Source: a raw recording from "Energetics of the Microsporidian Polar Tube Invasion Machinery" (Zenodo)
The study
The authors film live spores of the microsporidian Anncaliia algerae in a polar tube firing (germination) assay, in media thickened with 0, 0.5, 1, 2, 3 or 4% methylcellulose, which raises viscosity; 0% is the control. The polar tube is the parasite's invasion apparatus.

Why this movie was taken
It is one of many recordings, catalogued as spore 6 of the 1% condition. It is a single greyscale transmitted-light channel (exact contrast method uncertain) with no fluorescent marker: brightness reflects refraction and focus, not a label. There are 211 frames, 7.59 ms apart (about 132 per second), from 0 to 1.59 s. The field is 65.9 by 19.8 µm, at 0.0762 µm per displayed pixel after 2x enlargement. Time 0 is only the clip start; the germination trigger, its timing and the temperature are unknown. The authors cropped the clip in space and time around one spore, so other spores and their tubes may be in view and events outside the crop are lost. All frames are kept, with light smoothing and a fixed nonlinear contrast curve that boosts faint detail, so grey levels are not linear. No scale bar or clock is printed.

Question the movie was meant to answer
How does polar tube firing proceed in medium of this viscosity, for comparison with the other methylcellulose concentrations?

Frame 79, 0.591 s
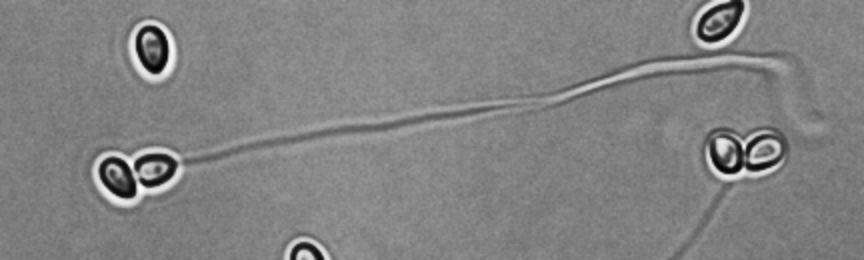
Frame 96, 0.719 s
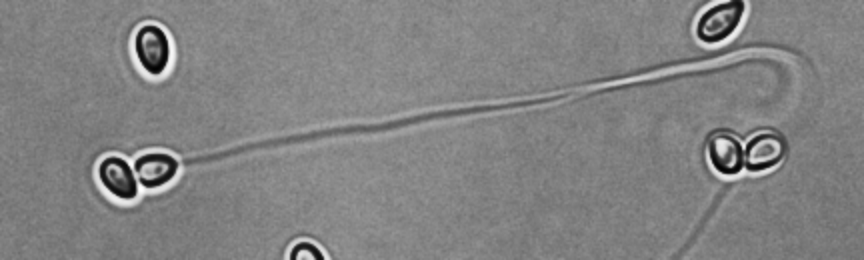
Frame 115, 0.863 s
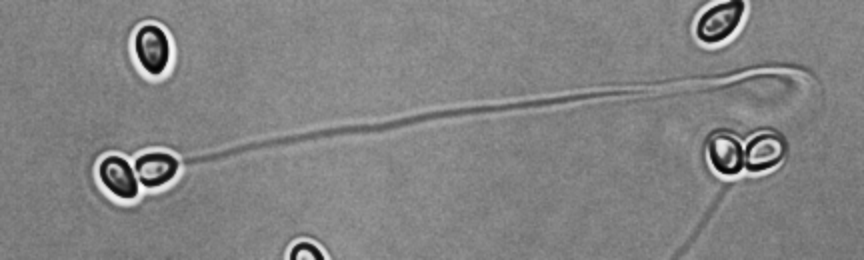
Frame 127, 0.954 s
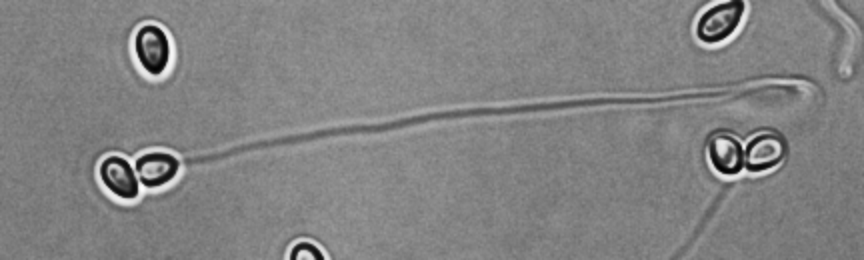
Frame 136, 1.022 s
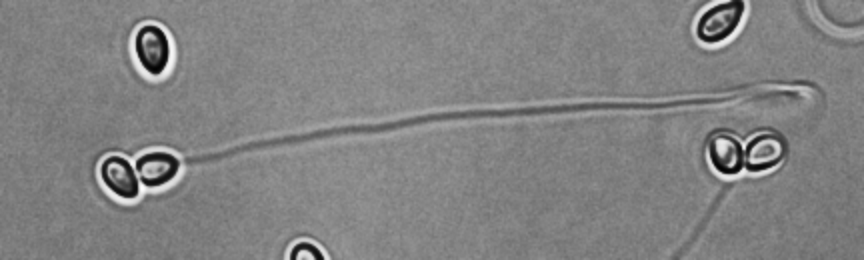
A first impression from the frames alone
The quiet tube behaves like a full, closed column that discharges in tens of milliseconds once the tip opens. Seen: visible extension stops near 0.59 s, then the shaft keeps high contrast along its length for about 0.8 s. A droplet appears at 1.423-1.431 s. Contrast loss starts beside the spore only about 25 ms later and reaches the hook by about 1.491 s. Known: sporoplasm travels through the tube, and a static phase before release is described in other work. Inference: if a compact packet were travelling during the quiet period, the shaft behind it should clear long before the droplet forms. Here the rear clears only after the front is out, so cargo probably fills nearly the whole tube and waits. Opening of the tip, not transit, would then set most of the delay. This sharpens the summary's 'transit or tip opening' question in favour of tip opening.

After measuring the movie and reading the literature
The parasite's "paused" tube may still be growing
After its fast shot, this parasite's invasion tube stays optically dense for up to a second and fades within tens of milliseconds after a cargo droplet appears at its tip, but in the two clips where the far end could be tracked it was still creeping forward during that supposed pause.

Microsporidia shoot out a thin tube and send the cell's contents through it. In Anncaliia algerae the shot is followed by a wait before a cargo droplet appears at the far end. The first reader proposed a full, closed column waiting for its tip to open. No cargo label exists here, so filling, tip opening and cause are untested.

What is seen. In the main clip shaft contrast is flat late in the hold, the droplet is plain at 1.435 s, and half the contrast is lost 30-61 ms later, broadly from spore side to tip. Spore-5 fades 40-85 ms after its droplet, with half-loss moving from spore to tip in three frames. Spore-12 also fades after its droplet, but all along the shaft at once, with the distal part starting first, and its contrast had already drifted down 6-12%. So fading after the droplet holds in 3 of 3 measured clips and by eye in three more, while rear-to-front order holds in 2 of 3, one of them imperfectly.

The word 'quiet' does not hold. In the main clip the end leaves focus near 0.6 s and keeps curling; the droplet forms at the end of a blurred returning limb. In Spore-5 the end creeps 3.4 to 9.1 um past a fixed kink over 1.1 s; in Spore-12 an in-focus tail grows about 2 um. That is 2 of 2 tracked clips. Against a tight link to release, tip motion is nearly flat for the last 30-90 ms in all three clips. The firing spore also brightens through the hold.

Processing. The contrast curve boosts faint, blurred detail, so a segment coming into focus could mimic growth in Spore-5; Spore-12 is in focus. Three- and five-frame averaging blurs timing by one or two frames, not by a second; clearing times used single frames. Cropping hides nothing at the tips used. Grey levels are not linear, so contrast is not amount. A moving bright-dark node at 0.6-0.9 s is probably a focus crossing, untested.

My reading: the tube is filled or distended before release, and slow finishing of its end takes up part of the wait, perhaps followed by a short closed pause. Continued feeding from the spore and loss of tension remain open.

Nearest paper opened, PMC7526891, describes the static phase, early nuclear entry and nuclei pausing in the tube. Electron microscopy already reports filled tubes and a closed tip that later opens. New is only the fading timing and the creep. Next test: film the tip in focus and compare its stopping time with droplet onset.

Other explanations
1. Strictly static full column gated only by tip opening, 15%. For: flat shaft contrast, fast clearing, tip nearly flat in the last 30-90 ms. Against: tip creep earlier in the hold in 2 of 2 tracked clips; spore interior changes. A SHORT closed wait is not excluded.
2. Continuous slow transit or feeding from the spore, 25%; can coexist with the best explanation. For: interior brightening through the hold, 6-12% shaft drift in Spore-12, and the 2020 authors' own hypothesis of travel in phase 2. Against: no clearing behind a packet, but a tube fed from behind would look flat too.
3. Fading is loss of tension or pressure, or focus change, rather than emptying, 25% as main cause. For: tube straightens and spore is pulled in as it fades; Spore-12 fades all at once. Against: ordered half-loss in Spore-5; other objects keep focus.
4. Apparent tip creep is a blurred segment coming into focus or uncoiling, 30% for Spore-5 and the main clip, 20% for Spore-12, which is in focus beside an unchanged loop.
5. Droplet an unrelated particle, under 2%: it appears at the tube end.

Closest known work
- PMC7526891, opened, nearest: same species; static phase 790 +/- 360 ms then cargo; nuclei enter at about 500 ms and pause in the tube in seven of seven films. Same: hold length, cargo in the tube before release. Differs: tube called static at maximum length; no shaft fading or terminal creep measured in passages read.
- PMC7040029, opened: cites Takvorian et al. 2019 for filled A. algerae tubes and a closed tip with a terminal sac before it is forced open. Same: full tube, late tip opening. Differs: fixed EM, no timing. Original not found.
- PMC10931468, opened: V. necatrix, triphasic firing, thick cargo-filled and thinner empty tubes. Differs: static snapshots, other species.
- PMC10865828, opened: N. bombycis, nuclei and discontinuous membranes along the tube. Differs: stained snapshots.
- PMC10229552, abstract only: end-terminal part lacks PTP3.
Left as new: timing of shaft fading after the droplet, and slow creep of the end within the 'static' phase.

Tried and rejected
- Automatic trace at x>640 in the main clip jumped to a neighbouring spore; not used.
- Limb-front tracker before frame 158 hit the shaft; later values only.
- First Spore-5 tip trace saturated at the path end and was widened by a maximum filter; repeated with extended path and half-maximum threshold.
- Phase-correlation registration failed to run; template matching used.
- Box contrast in Spore-9 and 4% Spore-3 was dominated by spores and drift and showed no usable drop; judged by eye.
- Main tip tracker lost the tip after about frame 57; used for peak speed only.
- Droplet volume not measured: defocused and saturated.
- Claim of rear-first emptying in all clips withdrawn: Spore-12 does not show it.

